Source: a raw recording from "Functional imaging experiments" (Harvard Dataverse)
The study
Two-photon imaging of one mushroom body output neuron type (MBON03, MBON04 or MBON22) in each of 27 tethered adult Drosophila, in five 5-min trials: alone, second fly out of sight, second fly just admitted, and 1 h and 2 h later. Housing is inferred from file labels.

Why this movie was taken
It is the fifth trial of one female labelled group-housed, head-fixed on an air-supported ball, 2 h after a second fly entered and still with it; the alone trial is the control. MBON03 (MBON-beta'2mp) neurites express GCaMP6s and tdTomato. One field, three panels: top, GCaMP6s (green, calcium); middle, GCaMP6s dF/F, black (0 or less) to pale yellow (2 or more), F0 being each pixel's 20th percentile over this movie, with dim pixels damped; bottom, tdTomato (magenta, calcium-insensitive). Single plane, 0.311 µm/pixel, orientation unknown; 300 frames 1.00 s apart, each the mean of 8 raw frames, smoothed and rigidly aligned on tdTomato, edges filled by reflection. No timed stimulus; walking and encounters are not shown. Focal drift, deformation and bleaching are uncorrected, so changes shared with tdTomato may not be calcium. The authors excluded the first minute because laser onset appeared to affect fluorescence.

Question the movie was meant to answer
How does calcium in MBON03 neurites behave over 5 min in this social epoch, for comparison with the fly's other trials?

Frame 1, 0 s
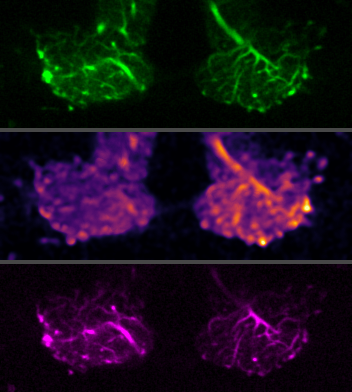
MBON03 is a mushroom body output neuron, and the two arbors facing each other across a dark gap are probably its left and right counterparts. From other work, its dendrites fill the β'2mp compartment of the medial lobe, where they collect cholinergic input from Kenyon cells. Local dopamine neurons adjust the strength of those synapses, and MBON03 releases glutamate, helping to bias approach or avoidance. Calcium entering through receptors and voltage-gated channels should therefore reflect both its input and its own excitability. The experiment asks how that activity behaves after 2 h of company, against the same fly alone.

Both arbors start above their own F0, but unequally. The one with a thick trunk feeding fine radiating branches is clearly higher, along the trunk, branches and a few very bright peripheral swellings; its partner is only moderately raised. Because trunk and twigs rise together, calcium is probably elevated across that whole neuron, as depolarization or spiking would produce, rather than at isolated synapses. tdTomato shows the branches but only faintly shows the upper trunk, which says little about calcium without a time course.

I hold this loosely: F0 comes from the entire movie, so later bleaching or drift would inflate these values, and the first minute carries the laser-onset effect. Nothing here can yet be tied to the other fly.

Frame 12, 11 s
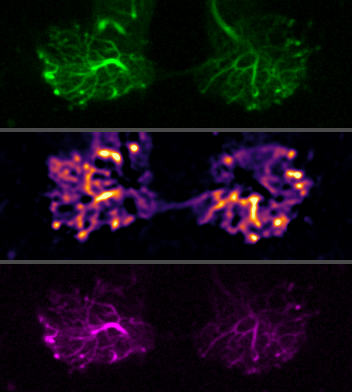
Both MBON03 arbors pass through a brief fluorescence peak. GCaMP climbs by about a fifth to a quarter in the first 2 s, then falls by about a fifth by 9 s, with a weak recovery at 7 s on the trunked side. tdTomato keeps the same form and dims by less than a tenth, so most of this belongs to GCaMP rather than to lost focus. It need not be a response to anything the fly met: the same fly's alone trial opens with a similar peak and loses about a sixth of its GCaMP signal by 11 s, so scan onset probably explains much of the shared timing. The one-sided recovery at 7 s is more likely to be MBON03's own calcium. The upper trunk declines while its branches rise, so my earlier reading of one whole-neuron elevation was too simple: dendritic calcium is partly local here.

By 11 s the imaged plane has changed: GCaMP and tdTomato both show different branches, including a thin process between the arbors, probably a midline-crossing neurite. Brain movement, possibly from the fly's own motor activity, is a likely cause. The patchy dF/F mostly reports which branches came into focus, not new activity. It also means F0 mixes planes, so the difference in amplitude between arbors is unreliable.

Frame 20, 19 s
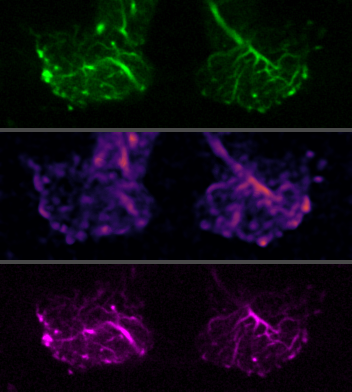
MBON03 calcium falls over this interval, while the brain switches reversibly between two positions. The original branches return by 14 s, the displaced view with its bridging neurite reappears at 16 s, and the original view is back by 18 s. Both channels show each switch, so this looks like repeated tissue movement, perhaps muscle-driven.

Matched views help separate calcium from focus. In the original plane, the trunked arbor is diffusely raised at 14 s, fades at 15 s and is lower by 18 s, while tdTomato barely changes. Its partner is less raised, dims by 15 s and recovers slightly by 18 s. In the displaced plane, the same branches in both arbors are dimmer at 16 s than at 11 s, so my focus explanation for 11 s probably missed some elevated calcium.

The two arbors thus share only part of their drive. At 19 s the trunk stays relatively high while twigs have dimmed, perhaps because thick neurites clear calcium more slowly, though slight refocusing could contribute.

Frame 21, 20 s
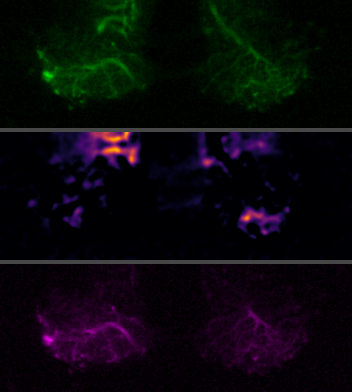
The brain moves again within a second, carrying a different set of MBON03 branches into the imaging plane, so this interval says little about firing. tdTomato dims and changes form in both arbors: the trunked side loses its sharp, forked branches for a finer, fainter mesh, while its partner keeps its arched main neurite and bright lateral swelling but loses many twigs. The near-total loss of dF/F across both arbors is therefore mostly tissue leaving focus, not MBON03 falling silent.

The high patches are equally ambiguous. They mark a looping process above the trunkless arbor and fine twigs deep in the trunked one, both of which newly appear in GCaMP. tdTomato is too weak around the loop to tell calcium from focus. Only a faint haze spans the midline where I described a bridging neurite, so my two-position account may be too simple; the brain could be stopping at an intermediate depth. Muscle contraction during movement or feeding-type behaviour is a plausible but untested cause.

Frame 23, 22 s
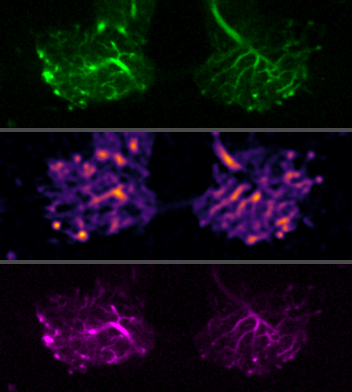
The brain keeps shifting under the imaging plane, and by 22 s it has carried MBON03 most of the way back, so the apparent recovery is largely tissue position rather than a burst of firing. The faint mesh at 20 s gives way at 21 s to the displaced view, with the bridging neurite back between the arbors and the trunk cut short; then trunk and forked branches return together in a view that lies between the displaced and the original ones. MBON03 is therefore sampled at a graded series of depths rather than at two fixed positions. The 20 s mesh still resembles the original branches, dimmed by nearly half, so it probably blends two depths crossed within that second.

tdTomato regains its branches along with GCaMP, which confirms that the arbors had not simply fallen silent. At 22 s dF/F is raised across both arbors, most on thick neurites and a few swellings that tdTomato also shows. Modest shared calcium is possible, but sharper focus could explain it. The loop above the trunkless arbor stays high at 21 s, then breaks into spots at 22 s, probably as the process leaves the plane.

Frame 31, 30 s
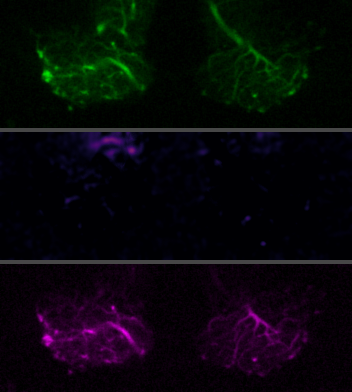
MBON03's clearest calcium change here is a fall in the trunked arbor between 27 and 29 s. Its branches and bright rim swellings lose about 15% of their GCaMP while tdTomato keeps nearly the same form and brightness. The partner arbor changes by only about 3%, which again suggests that the two sides share only part of their drive, perhaps through unequal Kenyon cell input or local modulation.

That comparison became possible after the brain shifted around 26 s, bringing the trunk into line with a long oblique branch. The redistribution from 25 to 26 s is therefore mainly tissue position. Between 23 and 25 s the view was already drifting: the trunkless arbor dimmed slightly against steady tdTomato, a possible small calcium decline, while its partner brightened in both channels, which is mostly focus.

At 30 s, dF/F nearly vanishes in both arbors, but tdTomato also drops by about a third while exactly the same branches remain in view. MBON03 has not fallen silent. Because each frame averages a whole second, the brain could have left the plane for part of it; reduced excitation or collection is less likely. The 20 s collapse may have included such a loss as well as the movement I described.

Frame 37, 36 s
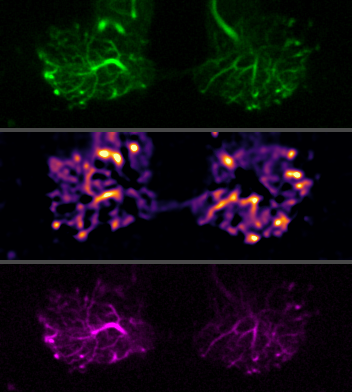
The fly's brain makes two large, brief excursions out of the imaging plane here, and these dominate the signal more than MBON03 firing does. GCaMP and tdTomato fall to about a tenth at 31 s and again at 34 s, leaving only faint branches, so neither collapse shows silence. Each is followed by the same order of return. At 32 and 35 s a still more displaced set of branches appears, with the trunk reduced to a stub; at 33 and 36 s comes the displaced view already seen at 11 s, with the arched main neurite and the trunk re-entering. The bridging neurite is visible in both stages. That order suggests tissue recoiling through successive depths after a repeated motor act, perhaps proboscis or head muscle contraction, though the muscles are not seen.

The best calcium comparison is 33 with 36 s, on the same branches. The trunkless arbor brightens by the same factor in GCaMP and tdTomato, so its large gain in dF/F is not calcium; the 33 s frame is simply dimmer, probably because tissue was away for part of that second. The trunked arbor's GCaMP outgrows its tdTomato by about a fifth, so a modest rise on that side alone is possible.

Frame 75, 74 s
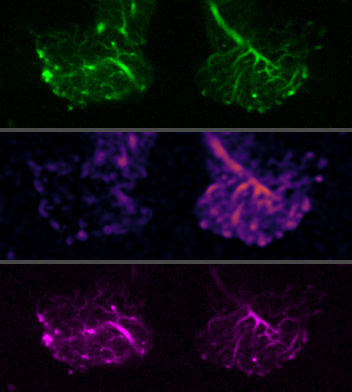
MBON03 calcium now swings up and down every 10 to 15 s in both arbors. In nearly the same view, GCaMP falls from 47 to 51 s by about a sixth in the trunkless arbor and a third in its partner, while tdTomato drops only a few per cent. It then climbs to a peak at 58 s, about a third and 60% above the trough, and falls again by 64 s. A further rise peaks at 70 to 71 s, after which the trunkless arbor drops back quickly while its partner's branches stay raised at 74 s. The arbors mostly move together, so common drive is likely, but the slower fall on the trunked side needs something side-specific. Each arbor reading its own hemisphere's Kenyon cells could supply that. Dopamine is a weaker candidate, since most mushroom body dopamine axons reach the matching compartments of both hemispheres (PMC4273437).

The brain also makes short excursions at 52 and 65 s, both as calcium reaches a trough; some of the dimming in those frames is lost focus, but the recovery is confirmed in matched views. The shift at 68 s brings back the bridging neurite and makes dF/F patchy. The intense dF/F at 36 s now looks mostly like branches absent from the usual plane. The 61 to 74 s divergence falls after the excluded minute, making laser onset a less likely cause.

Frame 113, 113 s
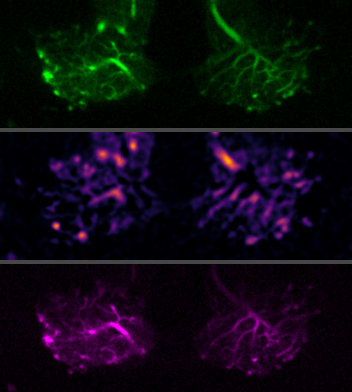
MBON03 calcium sinks to a trough and then rises strongly in both arbors, most in the trunked one. That arbor's trunk and branches lose dF/F from 74 to 82 s while tdTomato nearly holds, and its partner falls only slightly. The brain then moves through the displaced view at 84 and 87 s, and by 90 to 92 s both arbors are bright: in views matched to 79 or 80 s, GCaMP has gained roughly a fifth or more over tdTomato, with the trunked arbor rivalling its 58 s peak. Calcium eases by 97 s, rises again by about 106 s, and falls by 113 s. The repeated shared rises of unequal size fit common Kenyon cell input scaled by side-specific synaptic strength or excitability; baselines set by different focal histories could exaggerate the inequality.

Smaller shifts at 100 and 113 s make dF/F patchy. Between those two similar views both arbors' branches lose dF/F, mainly the trunked one's, so that decline is probably calcium, although focus is not identical. The upper trunk stays bright in these shifted views and is dimmer at 107 s, which favours refocusing over the slow calcium clearance I suggested at 19 s. The rise after the movement at 84 to 87 s raises the possibility of motor-linked input, but the movement's cause is unseen.

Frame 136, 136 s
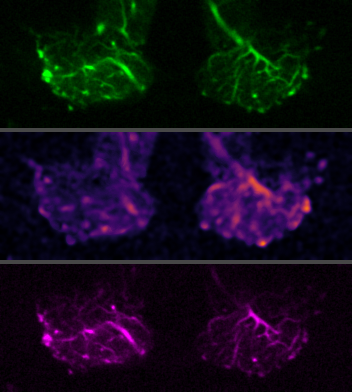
MBON03 calcium dips on both sides by 122 s and then climbs into a rise that ends much stronger on the trunked side. At 132 s that arbor's GCaMP is about a third above its 117 s level in essentially the same view, across trunk, branches and rim swellings, while tdTomato gains less than a tenth. The two arbors do not rise in step. The trunkless arbor has already reached its plateau by 130 to 131 s; its partner then jumps by a further 18% within one second, at 132 s, while the trunkless side does not move. Both remain higher at 136 s than in the matching view at 121 s, though the trunked arbor has begun to decline.

Trunk and twigs rising together favours broad depolarization over calcium confined to a few synapses; another output neuron, MBON-α3, is electrotonically compact in a model built from its anatomy and recordings (PMC10069864). Shared Kenyon cell drive with a side-specific extra component fits best, and bleaching cannot produce a rise. In size this resembles the peaks at 58 and 91 s, but the steady view makes it better controlled.

Before this, calcium was low: in the shifted view, both arbors are dimmer at 125 than at 113 s. The patchy dF/F at 113, 125 and 128 s mainly marks branches brought in by that shift. Nothing here ties the rise to a social encounter.

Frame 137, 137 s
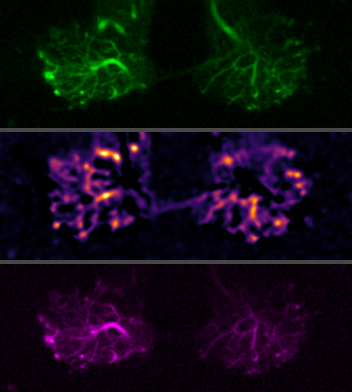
The fly's brain moves within a second and carries MBON03 back to the displaced view, so the calcium rise that preceded it can no longer be followed on the same branches. Both channels show the switch: in the trunked arbor the strong oblique branch gives way to a ring-like fork with a descending branch, while its partner's main neurite becomes arched with finer branches fanning around it.

The intense dF/F on these branches, beside near-zero gaps where others have left the plane, is mostly an exchange of neurites. Some of the earlier rise may persist, but this pair cannot show it. The bridging neurite returns too; tdTomato is too faint there to judge its calcium. If it truly links the two sides, perhaps as a crossing axon, shared signals might partly reflect intermingled processes rather than only common input. The repeated return to this view fits a recurring motor act, still unseen.

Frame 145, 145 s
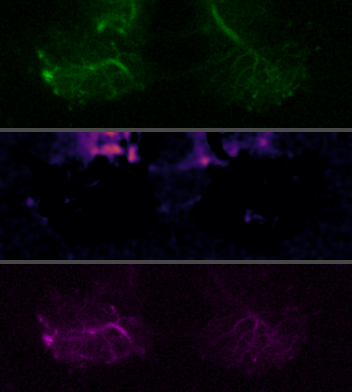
MBON03 calcium falls on both sides after the preceding rise, and the brain then shifts out of the imaging plane again. The strong oblique branch is back by 138 s, so the event can be followed after all. From 138 to 144 s, both arbors lose dF/F while tdTomato keeps nearly the same branches and brightness. Slight refocusing may exaggerate the first step, but the decline from 141 to 144 s is better matched. Falling Kenyon cell drive, with calcium being pumped out, is a likely cause.

The trunkless arbor approaches its F0 first, while its partner's trunk stays raised as its twigs dim. This modestly revives slower clearance in thick neurites, though a low F0 from frequent absences from the plane could also keep the trunk's dF/F high.

At 145 s both channels dim abruptly and fine branches blur, so the near-zero dF/F is not silence. Raised signal above the arbors probably reflects processes entering focus; tdTomato there is too faint to establish a calcium rise.

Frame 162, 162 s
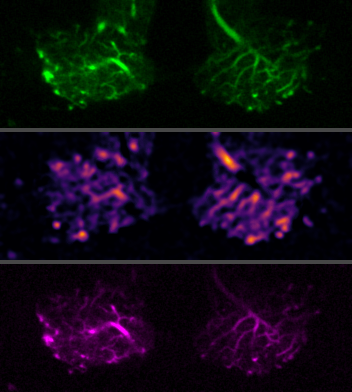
MBON03 calcium sinks toward its F0 on both sides, then rises within about two seconds in both arbors. Once the brain has returned to the imaging plane at 148 s, both arbors are modestly raised, more so on the trunked side. By 151 s the trunkless arbor is near F0, and by 156 s its partner has largely followed, while tdTomato on the same branches barely changes. Weakening synaptic drive with calcium being cleared would explain this.

Both arbors are still near F0 at 160 s. The brain leaves the plane briefly at 161 s, and when the branches are back at 162 s trunk, branches and rim swellings are bright. In the closely matched view at 153 s GCaMP is 14 to 19% lower with the same tdTomato, so most of the excess is calcium. The rise therefore brackets a movement, which fits motor-linked or arousal-linked input, perhaps reaching both sides through Kenyon cells or dopamine neurons, but a common cause or chance timing remains possible.

The two sides are closer in strength than in the 132 s event, favouring common input with a variable, rather than fixed, side bias.

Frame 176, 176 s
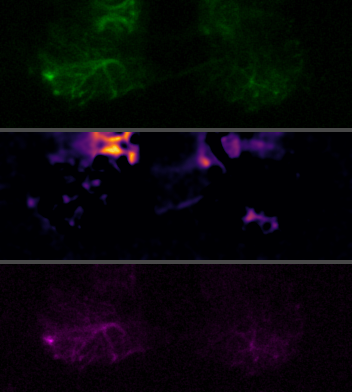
MBON03 calcium relaxes twice here, more completely in the trunkless arbor, as the brain makes small returns between views. From 162 to 167 s that arbor falls near F0 while its partner stays modestly raised. At 169 s the trunkless arbor is high again: it carries 11 to 12% more GCaMP than in the matching views at 162.5 to 164 s with the same tdTomato, so this second rise is real and not just refocusing, while its partner gains much less. Both then decline by 174 s.

At 167 and 174 s, in nearly the same view, the trunkless arbor is similarly low, while its partner is slightly higher at 174 s. The two arbors thus keep separate courses within one shared pattern, as independent Kenyon cell input to each hemisphere would allow. The trunked arbor's oblique branch brightens in tdTomato as dF/F falls, so refocusing still shapes individual branches. The 169 s rise accompanies a small shift of the tissue, which again leaves motor-linked input possible.

At 176 s both channels lose more than half their signal and the arched neurite returns, so the collapse is displacement or optical loss, not silence. Bright processes above the trunkless arbor probably entered focus.

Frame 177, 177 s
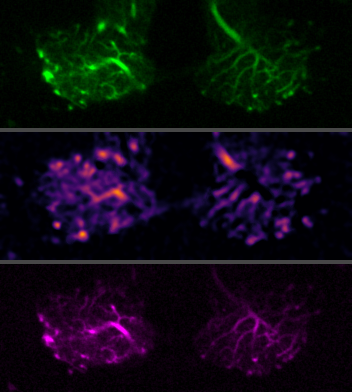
The fly's brain springs back towards its usual depth within a second, and MBON03 returns with its side bias reversed. Much of the apparent activation is tissue: tdTomato regains sharp branches along with GCaMP in both arbors, the arched neurite gives way to a thick, short-forked one on the trunkless side, and the trunk and its descending branches reappear in the partner. The intense processes above the trunkless arbor vanish at the same moment, leaving a few spots, which supports my reading that they had only passed through focus.

Calcium has changed too. In the very similar view at 170 s the trunked arbor was the brighter in dF/F; now its GCaMP is about 15% lower relative to tdTomato, while the trunkless arbor is slightly higher, and well above its low level just before the excursion. A drive that reached one hemisphere more than the other during the movement would explain this. A fixed advantage for the trunked neuron would not.

Along the trunked neuron, dF/F is high in the upper trunk but near zero where it meets its branches, although tdTomato shows that junction clearly. A broad depolarization would probably not stop so abruptly in one continuous neurite, so different depth histories, and hence different F0 values, are likelier. The quick recoil again suggests a brief motor act.

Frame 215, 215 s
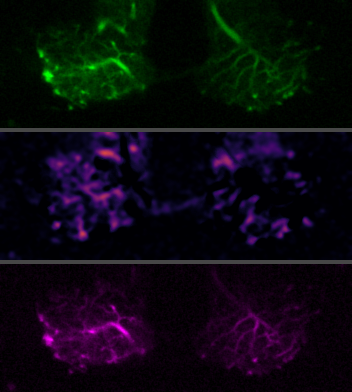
MBON03 calcium keeps rising and falling, at first with opposite timing in the two arbors and then together. After 177 s the trunkless arbor is the higher one. Its partner starts low, then between 178 and 184 s gains nearly 30% in GCaMP against 7% in tdTomato, so it catches up some 7 s late. Both then fall to a low at 190 s; against the matching view at 177 s the trunkless arbor has lost 17% while tdTomato barely changes. They rise together to a diffuse elevation at 197 s, and in the same view both lose about a fifth by 204 s, when the trunkless arbor is near F0. By 209 s both have partly recovered. Shared Kenyon cell drive that waxes and wanes every 10 to 15 s fits the later swings, with side-specific input needed for the first. Bleaching cannot make the signal climb back.

The brain is restless throughout, with excursions at 179 to 180, 191 and 205 s, the last two at calcium lows. At 215 s the trunked arbor's branches dim in both channels as the bridging neurite reappears, and an arched process above its partner brightens, so that patchy dF/F mainly marks displacement, not a new response.

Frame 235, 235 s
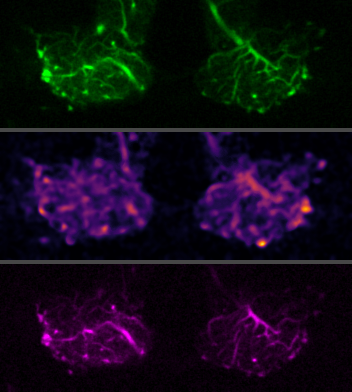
MBON03 calcium rises in both arbors at the end of this interval, and this rise is well matched for focus. Between 232 and 235 s the same branches stay in view with only 2 to 5% more tdTomato, yet GCaMP climbs by a fifth in the trunkless arbor and a third in its partner, with dF/F peaks at a few rim swellings in the trunked one. Common Kenyon cell drive remains the simplest explanation. The upper trunk barely changes, unlike at 132 s, so this rise may be mainly dendritic, although the trunk may be partly out of focus.

Earlier, the similar shifted views at 218 and 228 s show the trunkless arbor gaining dF/F while its partner's branches change little, so the trunkless neuron again takes the lead, which argues against a fixed advantage for the trunked one. The fall that follows is also real: from 227 to 232 s the trunkless arbor loses about 15% of its GCaMP in a matched view with steady tdTomato, and its partner about 10%. MBON03 thus rises, falls and rises again within about 10 s.

A long process descends to the "trunkless" arbor, faintly in tdTomato too. It is possibly that neuron's own trunk, so my label may reflect only the imaging depth.

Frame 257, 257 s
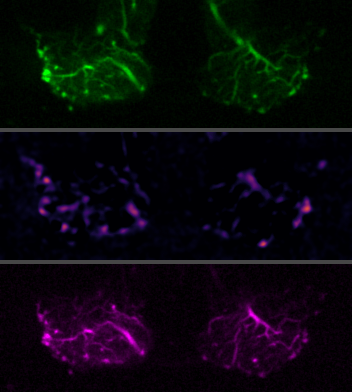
MBON03 calcium falls from a broad elevation to near its F0 in both arbors, in one of the best-controlled declines of the trial. The same branches are in view at 235 and 257 s, and GCaMP has dropped by a quarter in the trunkless arbor and over a third in its partner, against 8 to 10% in tdTomato; ordinary bleaching is unlikely to explain the excess. The course is uneven. Both arbors dip at 239 s and recover by 241 to 242 s, especially the trunkless one. They then lose about 14% within a second at 243 s and climb back by about a fifth to 247 s, all in closely matched views. From there they sink. After a brief displacement at 250 s that exposes the bridging neurite, calcium is lower at 253 s and lower still at 257 s. The fast shared reversals fit common Kenyon cell drive switching on and off, and the final sink fits that drive fading with calcium pumped out.

The process descending to the trunkless arbor falls with it, weakly supporting my guess that it is that neuron's trunk. The rim swellings stay high while the surrounding twigs approach F0, so the peaks I noted at 235 s probably owe much to low F0 from their frequent absence from the plane, rather than locally strong input.

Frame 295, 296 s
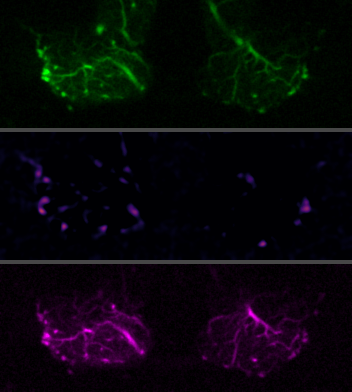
MBON03 calcium sinks to its lowest well-matched level of the trial, then partly recovers in the trunkless arbor only. dF/F changes little by 263 s, is lower by 270 s and is near F0 across both arbors from about 274 to 292 s. From 270 to 283 s, on the same branches, GCaMP loses a further 16 to 21% while tdTomato loses 3 to 4%, so reduced calcium, probably from weak Kenyon cell drive, is the likeliest cause. Bleaching explains little of it: in this fly's four other trials GCaMP at this stage stays within about 8% of its earlier mean, whereas here it is down by a quarter to a third.

The rebound is small and one-sided. By 294 s the trunkless arbor has about 13% more GCaMP than in the matching view at 290 s, with tdTomato unchanged, while its partner does not rise. It has begun to ease by 296 s. The thick neurite, rim and descending process regain signal together, which modestly supports my trunk interpretation, and the bias has again moved to the trunkless side.

The brain is still for most of the decline, but it does leave the plane briefly at 286 to 287 s, exposing the bridging neurite, and calcium is no higher afterwards. Movement therefore does not by itself activate MBON03. Any social effect needs comparison across trials.

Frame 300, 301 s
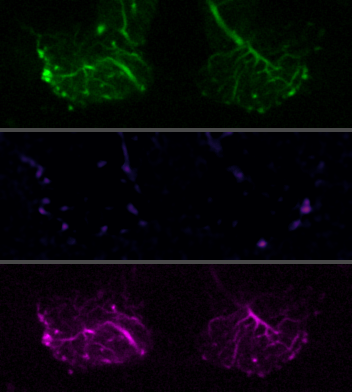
MBON03 ends the trial with calcium near its lowest level on both sides, and the small patches that come and go mainly follow the brain's position. At 297 to 298 s the brain shifts, fanning out the trunked arbor's branches, and dF/F is close to F0 across both arbors even though tdTomato stays sharp. That points to low calcium rather than lost signal, at this depth as well as the usual one, so Kenyon cell drive is probably weak. Bleaching is a poor explanation, because this fly's other trials show no comparable late loss of GCaMP.

The view returns by 299 s, and at 300 s the same patches light up as at 296 s, on rim swellings and segments of thick neurite, with the same GCaMP and tdTomato brightness in both arbors. Calcium has therefore not changed across the shift; the patches fade and return because these pixels have a low F0 and move in and out of the plane. They weaken at 301 s as the trunk comes slightly more into view, and the trunked arbor's brightening in that frame cannot be separated from refocusing.

The brain moves here without a calcium rise, which counts modestly against obligatory motor-linked input.

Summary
MBON03 integrates Kenyon cell input in the β'2mp compartment, where, from other work, dopamine adjusts synaptic strength and glutamate output biases approach or avoidance. Here its two arbors, probably left and right counterparts, fluctuate in calcium over seconds to tens of seconds, mostly together. Both start high and peak at 2 s, but that lies within the excluded minute, and the same fly's alone trial opens similarly. Shared rises then recur, peaking near 58, 71, 91, 106, 132, 162–170, 184, 197, 227, 235 and 247 s, with troughs near F0 at 83, 156–160 and 204 s. The trunked arbor dominates early, most sharply at 132 s, when trunk, branches and rim swellings stand high together; the trunkless arbor leads at 177 and 227 s. After 247 s calcium sinks and stays near F0 from about 274 s, apart from a small one-sided rebound at 294 s. Throughout, the brain moves among several depths, exchanging the branches in view. Abrupt losses at 30–34, 145 and 176 s are therefore not evidence of silence.

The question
The movie answers partly. In this epoch MBON03 shows repeated, largely shared calcium rises of unequal size, ending in low activity. Well-matched evidence is the rise from 117 to 132 s, the rise from 232 to 235 s and the falls from 197 to 204 and 235 to 257 s, with tdTomato changing by 10% or less. The contrast between 0 and 301 s is weaker evidence: GCaMP falls by 42% and 56% in the two arbors, but tdTomato also falls by about a third. The decline after 247 s is unlikely to be ordinary bleaching, since GCaMP at 260–280 s is down by a quarter to a third here but within about 8% of its earlier mean in the fly's four other trials. Between 1 and 4 min, matched-view GCaMP/tdTomato varies by 6–8% here, against 4–5% alone, 5–6% with the second fly out of sight, 6–7% just after it entered and 6–9% at 1 h. One fly, a fixed trial order and more brain movement in later trials cannot separate company from time on the rig. dF/F cannot give absolute calcium across trials, and encounter times are not shown.

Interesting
1. The arbors share timing (correlation about 0.8 after removing slow trends) but not amplitude: the trunked side jumps alone at 132 s, whereas the other leads at 177, 227 and 294 s. Separate Kenyon cell input to each hemisphere or side-specific synaptic gain could do this. Dopamine is less obvious, because most of these dopamine axons innervate both hemispheres (PMC4273437). I am fairly sure of the asymmetry and its reversals. Volumetric imaging of both sides' Kenyon cells and MBON03 together would test this.

2. Large brain excursions tend to begin when calcium is low, and calcium recovers to average in the following seconds (for example 52, 65, 84 and 161 s); excursions in the 1 h trial also begin at low calcium, more weakly. A change of behavioural state, such as the end of a quiet period, could link the two. The excursion at 286 s and the shift at 297–298 s bring no broad rise, so any motor input is not obligatory, and residual defocus could deepen the lows. Synchronized video of legs and proboscis, with fast volumetric imaging, would test this.

3. A thin neurite spans the midline in the displaced view (137 s). Each MBON-β'2mp cell places its dendrites in the opposite hemisphere and sends a minor axon back to its own side (PMC4273437), so a crossing neurite is expected, though which one is imaged is unknown. Crossing branches could mix one neuron's output with the other's dendritic signal. I am confident it exists, unsure of its identity. Single-neuron labelling or connectome tracing would identify it; unilateral activation would test its influence.

